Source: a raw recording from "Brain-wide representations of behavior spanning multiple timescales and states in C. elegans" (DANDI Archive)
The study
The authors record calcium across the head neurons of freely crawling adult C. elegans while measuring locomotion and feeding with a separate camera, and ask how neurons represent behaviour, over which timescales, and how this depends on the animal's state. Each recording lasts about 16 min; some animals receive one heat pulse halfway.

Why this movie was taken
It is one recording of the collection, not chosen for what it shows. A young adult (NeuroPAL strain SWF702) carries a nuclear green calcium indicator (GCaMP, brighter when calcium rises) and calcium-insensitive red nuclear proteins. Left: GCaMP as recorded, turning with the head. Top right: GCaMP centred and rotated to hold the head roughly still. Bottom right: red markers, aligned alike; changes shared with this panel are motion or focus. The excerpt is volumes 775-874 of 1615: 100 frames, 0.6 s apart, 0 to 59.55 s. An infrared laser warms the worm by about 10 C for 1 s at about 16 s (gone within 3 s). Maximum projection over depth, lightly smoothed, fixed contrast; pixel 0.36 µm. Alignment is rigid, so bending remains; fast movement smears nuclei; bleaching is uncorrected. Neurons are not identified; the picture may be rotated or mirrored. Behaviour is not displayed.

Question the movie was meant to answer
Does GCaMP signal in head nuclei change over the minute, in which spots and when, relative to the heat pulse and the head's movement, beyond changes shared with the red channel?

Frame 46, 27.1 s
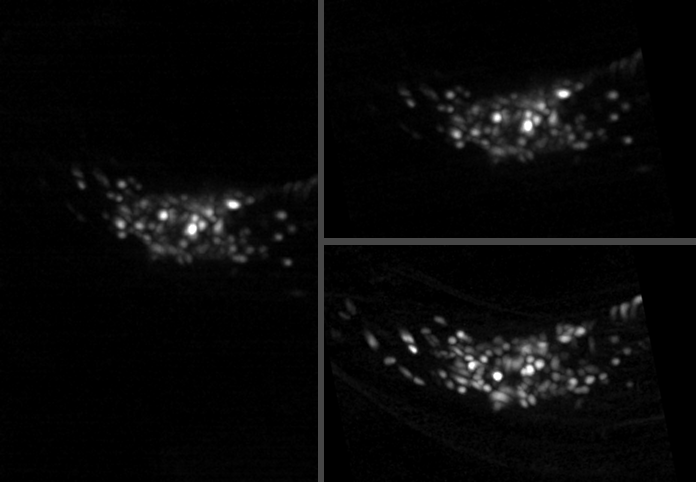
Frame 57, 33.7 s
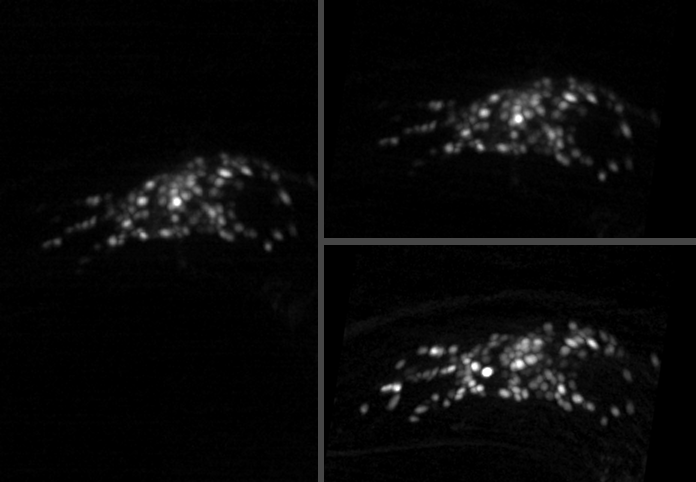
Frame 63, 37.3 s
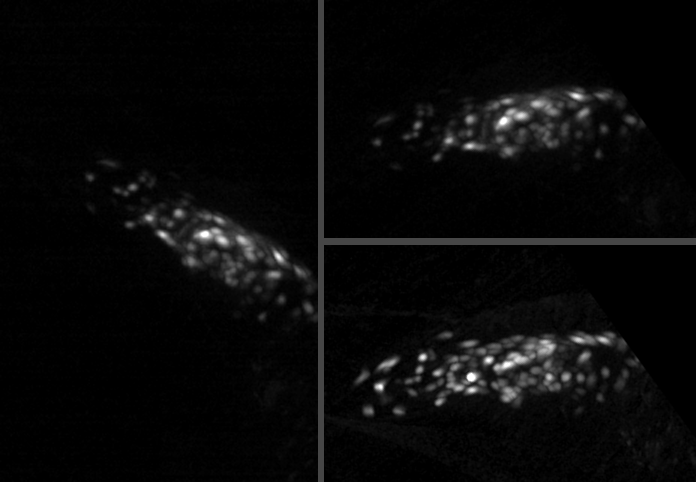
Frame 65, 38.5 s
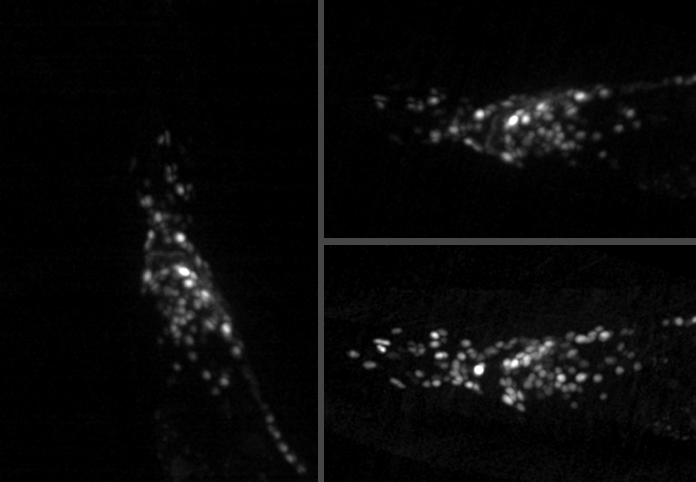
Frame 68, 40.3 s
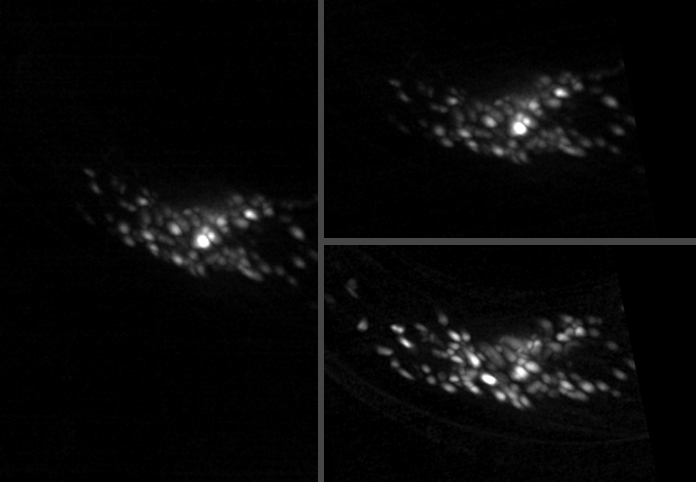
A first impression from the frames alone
Cord-side nucleus brightens a few seconds before reversals end and stays high into the ventral turn and forward run: possible prospective turn signal. Frames: this nucleus rises from about 24 s and stays bright to about 33 s. It is bright again at about 38-40 s and 42-47 s, and from about 55.3 s, without clear red rises. Relative to reversal onset its delay varies (about 7, 2 and 3 s). Relative to reversal end it leads by a similar 2-3 s in the two completed reversals (27.1 and 40.3 s), each followed by a deep ventral bend. It does not grow as the bend deepens at 41.5 s and it outlasts straightening at 43.9 s, so curvature alone does not explain it. Inference: it may belong to circuitry preparing the reversal-to-turn switch. The third reversal is a caution, because the worm is still backing at 59.5 s. Only two complete episodes are visible.

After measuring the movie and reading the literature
Neuron bright around the worm's reverse-to-forward switch
In one heat-shocked worm, a head neuron began to brighten late in two completed backward runs and was brightest in the turns and forward runs that followed, so it tracks the change back to forward crawling but has not been shown to predict it.

The claim that this neuron anticipates the end of a reversal did not pass. It leads the end in 2 of 2 completed post-pulse reversals (half-rise 1.8 and 2.4 s), but sliding the two end times gives rises as large at 6 of 41 positions. In the last reversal it rises at least 3.7 s before any end and falls back while the worm still reverses. None of five other movies shows the lead.

The brightening itself is real. A single low-red nucleus just ahead of the nerve ring, slightly on the cord side, was followed in 99 of 100 frames. Before the heat pulse it is mostly 150-340 units. It climbs late in the first long reversal (913 at 26.5 s) and stays high through the ventral bend and early run. In the second reversal it reaches 825, falls to 492 as the bend begins, then climbs to about 980 as the bend completes and the worm runs forward. In the last it reaches 829 and falls to 456. Red in the same place hardly changes before the two ends. No second bright spot lies within 9 px in these windows. The depth projection could still hide an exact overlap, and plateaus are partly clipped.

A simpler relation fits better. After the pulse, activity follows velocity: r = 0.77 over 14 three-second bins, matched by 0 of 13 circular shifts. Letting activity lead by 3 s gives 0.72, matched by 1 of 12. Activity is higher outside reversals (684) than in them (502); curvature explains little (maximum r 0.31). Slow forward movement before the pulse has low activity, so the pulse, time or speed may also matter; one pulse in one worm cannot separate them.

In unheated rec_16049396 a position-matched nucleus flares to 766, but 0.6-2 s after the reversal ends, in the ventral turn, in 1 of 2 reversals. Matching is by position only; the other four movies gave no safe match.

I infer a cell of the late-reversal, turn and run sequence. The nearest opened paper, PMC11326294, reports SAA peaking near reversal ends and RIV rising at the very end, peaking in ventral turns and staying high in the run. RIV is also recruited in thermal escape. What remains new is one post-heat example in an unnamed nucleus.

Untested: identity, cause, effect on behaviour, and how many other nuclei behave alike, because automatic tracking failed its check. The dataset's labelled traces could settle these. The Cell paper could not be opened.

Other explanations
1. Heat-evoked arousal with bouts only loosely tied to locomotion (0.15). For: the pulse separates low from high activity. Against: the velocity fit; the flare in unheated rec_16049396, if the same cell. Single heat pulse, so not separable from time.

2. True prospective reversal-end signal, SAA-like (0.1). For: half-rise leads in 2 of 2 completed post-pulse reversals (1.8 and 2.4 s). Against: 15% of shifts do as well; last reversal leads by at least 3.7 s and decays before the end; 0 of 5 other movies show it; the matched nucleus rises after the end.

3. Ventral curvature or proprioception, e.g. RMEV-like (0.1). For: long bouts surround the two deep bends; RMEV follows head bending. Against: maximum r 0.31 at +0.6 s; low at the start of the 41 s bend and in the 58.9 s bend.

4. Reversal command (0.02). Against: lower in reversals; negative relation to backing.

5. Motion, focus, mistracking or depth overlap (0.03). Against: flat red, continuous spot, no second peak in bright windows. Two nuclei exactly superposed in depth cannot be excluded. Small dips in smeared frames (40.3, 58.3, 58.9 s) may be motion.

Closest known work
Nearest: PMC11326294 (opened), Neural Sequences Underlying Directed Turning. Same: NeuroPAL brain-wide GCaMP in freely moving worms; late-reversal, turn and forward-run activity (SAA, RMD, RIV, SMD); SAAV in the reversal predicts ventral versus dorsal turn; silencing SAA or SMD lengthens reversals. Differs: identified cells, 32 animals, odour. What is left as new here: only a post-heat example in one unnamed nucleus.
PMC13246447 (opened): journal version, same findings.
PMC7338056 (opened): AIB ramps in reversals; RIV rises in reversals that lead to turns, also in thermal escape, but decays before the turn finishes, unlike the long bouts here; inhibiting RIV/SAA/SMB lengthens reversals.
PMC4854516 (opened): RMEV and RMED follow head bending; no reversal alignment in the passages read.
PMC13277833 (opening of abstract only): states after aversive stimuli.

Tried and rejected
Selection control (how many other nuclei also rise before both ends): automatic tracking of 59 nuclei failed validation on the target (median error 15.4 px, r 0.33 with the hand-checked trace), so its counts are discarded. The test is therefore missing, and picking a nucleus for its timing is uncorrected. Pure curvature tuning at lags of -4.8 to +4.8 s (max r 0.31) and reversal-on tuning. Half-rise from the minimum at 16.8 s in a check was rejected (smeared frame) and replaced in a check. The automatic cord-side window in other movies jumps between nuclei; only rec_16049396 was re-measured at hand-listed positions. Checks failed on array sizes. Not possible here: NeuroPAL naming, full 16-min alignment, ventral versus dorsal turns.

